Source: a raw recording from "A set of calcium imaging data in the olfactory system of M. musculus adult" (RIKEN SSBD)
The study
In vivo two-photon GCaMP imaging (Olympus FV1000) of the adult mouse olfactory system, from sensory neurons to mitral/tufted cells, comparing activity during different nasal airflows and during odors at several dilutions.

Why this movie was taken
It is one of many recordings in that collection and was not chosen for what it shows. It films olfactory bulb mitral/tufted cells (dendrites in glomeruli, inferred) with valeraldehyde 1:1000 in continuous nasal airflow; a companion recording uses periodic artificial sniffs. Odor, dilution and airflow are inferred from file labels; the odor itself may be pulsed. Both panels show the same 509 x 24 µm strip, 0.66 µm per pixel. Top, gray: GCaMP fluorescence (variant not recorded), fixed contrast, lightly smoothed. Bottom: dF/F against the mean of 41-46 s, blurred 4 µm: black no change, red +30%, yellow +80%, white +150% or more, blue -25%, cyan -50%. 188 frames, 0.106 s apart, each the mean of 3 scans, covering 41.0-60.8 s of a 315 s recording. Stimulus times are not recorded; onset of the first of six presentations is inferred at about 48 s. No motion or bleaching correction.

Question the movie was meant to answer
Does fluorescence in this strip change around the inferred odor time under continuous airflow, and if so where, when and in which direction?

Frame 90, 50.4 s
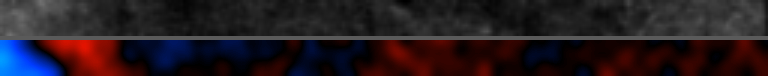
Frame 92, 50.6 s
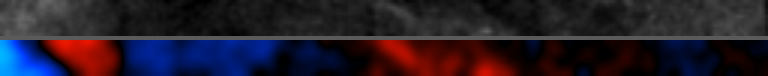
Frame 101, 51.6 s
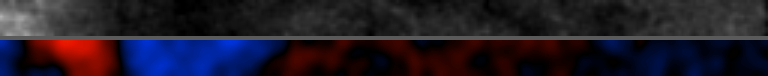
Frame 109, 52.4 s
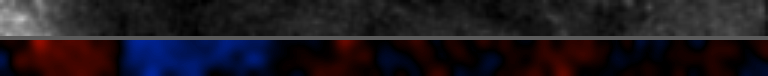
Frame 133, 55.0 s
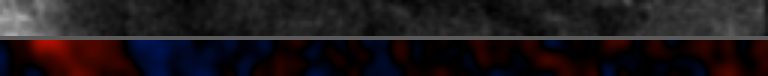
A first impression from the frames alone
A suppression filling the glomerulus follows excitation and outlasts it more than twofold. Seen: this tuft was excited from 48.8 to about 50.3 s, crossed baseline at 50.4 s, fell to about -16% by 51 s with nearly the same borders, and recovered to about -3% by 55.0 s. The neighboring flank stayed raised and the stretch beyond was near rest. Known: a drop in calcium below baseline requires tonic activity or tonic calcium entry to remove. Inference: in steady airflow without an obvious sniff cycle, the drop reveals a hidden tonic drive, probably airflow-sensitive sensory input. That drive could be interrupted by post-excitatory inhibition, adapted sensory neurons or intrinsic hyperpolarization. In the companion recording, the sniff cycle of the same tuft pauses for about a second after odor, which supports a neural cause. The far end peaked higher but showed almost no undershoot, so undershoot depth does not simply follow response size.

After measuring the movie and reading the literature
Some odor-excited patches dip below rest afterwards
After a short odor response, two of five excited patches in one strip of mouse olfactory bulb drop clearly below their resting calcium level, and these two are also the ones that pulse most with each artificial sniff in a companion recording; the cause is untested.

What cannot be tested comes first. The movie has one odor presentation, no airflow-off period, no sensory-axon imaging and no reference dye. The cause of the dip, and the idea that steady flow supplies a hidden drive, are therefore inference.

The dip itself is secure. A mitral/tufted patch about 95 µm wide is excited for 1.5 s, crosses baseline at 50.4 s and sinks to -17%, about ten times its baseline noise. It returns with a time constant of about 2 s. Every one of 30 frames from 50.8 to 54 s lies below three standard deviations, and all 516 pixels of the patch fall. Scan averaging and blur cannot make this, since both neighbours are above rest and the separately rendered gray panel shows it. Lateral motion does not explain it. It repeats in the one other movie, with the same layout along the strip.

Two of five excited patches dip strongly. They are the two that pulse most with artificial sniffs in the companion; none of the three weakly pulsing patches falls more than 2.4%. Across 17 excited bins, sniff modulation predicts the dip (rho -0.65). But this is a contrast between patches, with a one-in-ten chance of arising at random. Outside the two patches the relation vanishes (10 bins, rho +0.19), and there larger odor responses go with deeper dips (rho -0.73). Over the whole strip, response size does as well as modulation. The far end, which barely pulses, has a small but repeatable dip. Both factors may matter.

In the companion the patch lacks full sniff peaks between 49.6 and 51.8 s and then regains them cycle by cycle, while neighbouring regions cycle from about 51 s, so the air was moving. Troughs in the two movies are similar although resting levels differ. The simplest reading is a temporary loss of ongoing activity. Whether steady flow drives that activity is doubtful on present evidence: rest under steady flow is slightly below the trough between sniffs. Spontaneous firing would serve as well. Adapted sensory neurons, local inhibition and afterhyperpolarization remain open; published paired imaging leans toward reduced input.

Excitation followed by suppression is known in these glomeruli (PMC8059884), as is airflow-dependent basal activity (PMC13116878). What remains new is the within-strip comparison, in two patches of what is presumably one animal, and the likely source paper, Iwata et al. 2017, could not be opened and may contain it. The next tests are the five other presentations, an airflow-off period and axon imaging.

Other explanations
1. Intrinsic afterhyperpolarization or local GABA inhibition of tonically active M/T cells, input unchanged. For: follows excitation; residual dependence on response size. Against: T3 and T4 do not dip, though they may have no tonic activity to show. About 35-40% as main cause.
2. Adapted or refractory sensory neurons. For: missing then growing sniff cycles; glutamate and calcium suppression usually go together in published imaging. Against: nothing direct; no axon imaging. About 45%.
3. Lateral inhibition from other glomeruli. The 265-320 µm band falls during odor and rebounds. Against: T2's dip begins as the others decay. About 10%.
4. Movement or focus. Against: checks, repeat in the companion. Local axial motion is not testable; under 3%.
5. Bleaching, hemodynamics, indicator photophysics. Against: recovery; only a tiny dip in the strongest responder. Under 4% for T2, but not excluded for T5's -2.4%.
6. Airflow change at odor-off. Against: T3 and the dark band keep cycling in the companion. Not checkable in the steady-flow movie; about 5%.

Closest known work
Nearest opened: PMC8059884 (passages). Same: excitation followed by suppression in glomerular M/T signals (biphasic in 26 of 748 glomerulus-odor pairs for glutamate), with calcium suppression nearly always accompanied by glutamate suppression. Differs: scored from odor onset to 500 ms after offset with inhalation; passages read do not relate post-odor dips to airflow modulation. 
PMC13116878 (passages). Same: glomerulus-specific basal activity, partly endogenous and airflow-evoked sensory spiking, reduced by nostril plugging. Differs: no post-odor loss in passages read.
PMC3610170 (passages): GCaMP2 M/T glomerular imaging, habituation and sniff dependence; no matched steady-flow dip in passages read.
PMC6397952 (passages): concentration-change coding, history-dependent adaptation; spikes, between sniffs.
PMC7378796: only reference-list passages returned.
Abstracts only: PMC4585128, 30-s odor habituation; PMC4463813 and PMC8982644, mitral afterhyperpolarization.
Left as new: the same-strip comparison of post-odor dip with sniff modulation, in two of five patches.

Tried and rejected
A graded law linking sniff modulation to dip depth: rejected, absent in the 10 excited bins outside T1/T2. That response size is irrelevant, as an earlier draft implied: rejected. Resting brightness as predictor: none among excited bins (rho 0.02). Gray-panel percentage as depth: rejected, inflated by black level. First registration script failed, replaced. Residual rhythm at the sniff frequency in T2 under steady flow: only 3% of power. Inside T1/T2, 7 bins: modulation v dip rho -0.68, p 0.09 in colour, -0.93 in gray; too few and spatially linked to use.

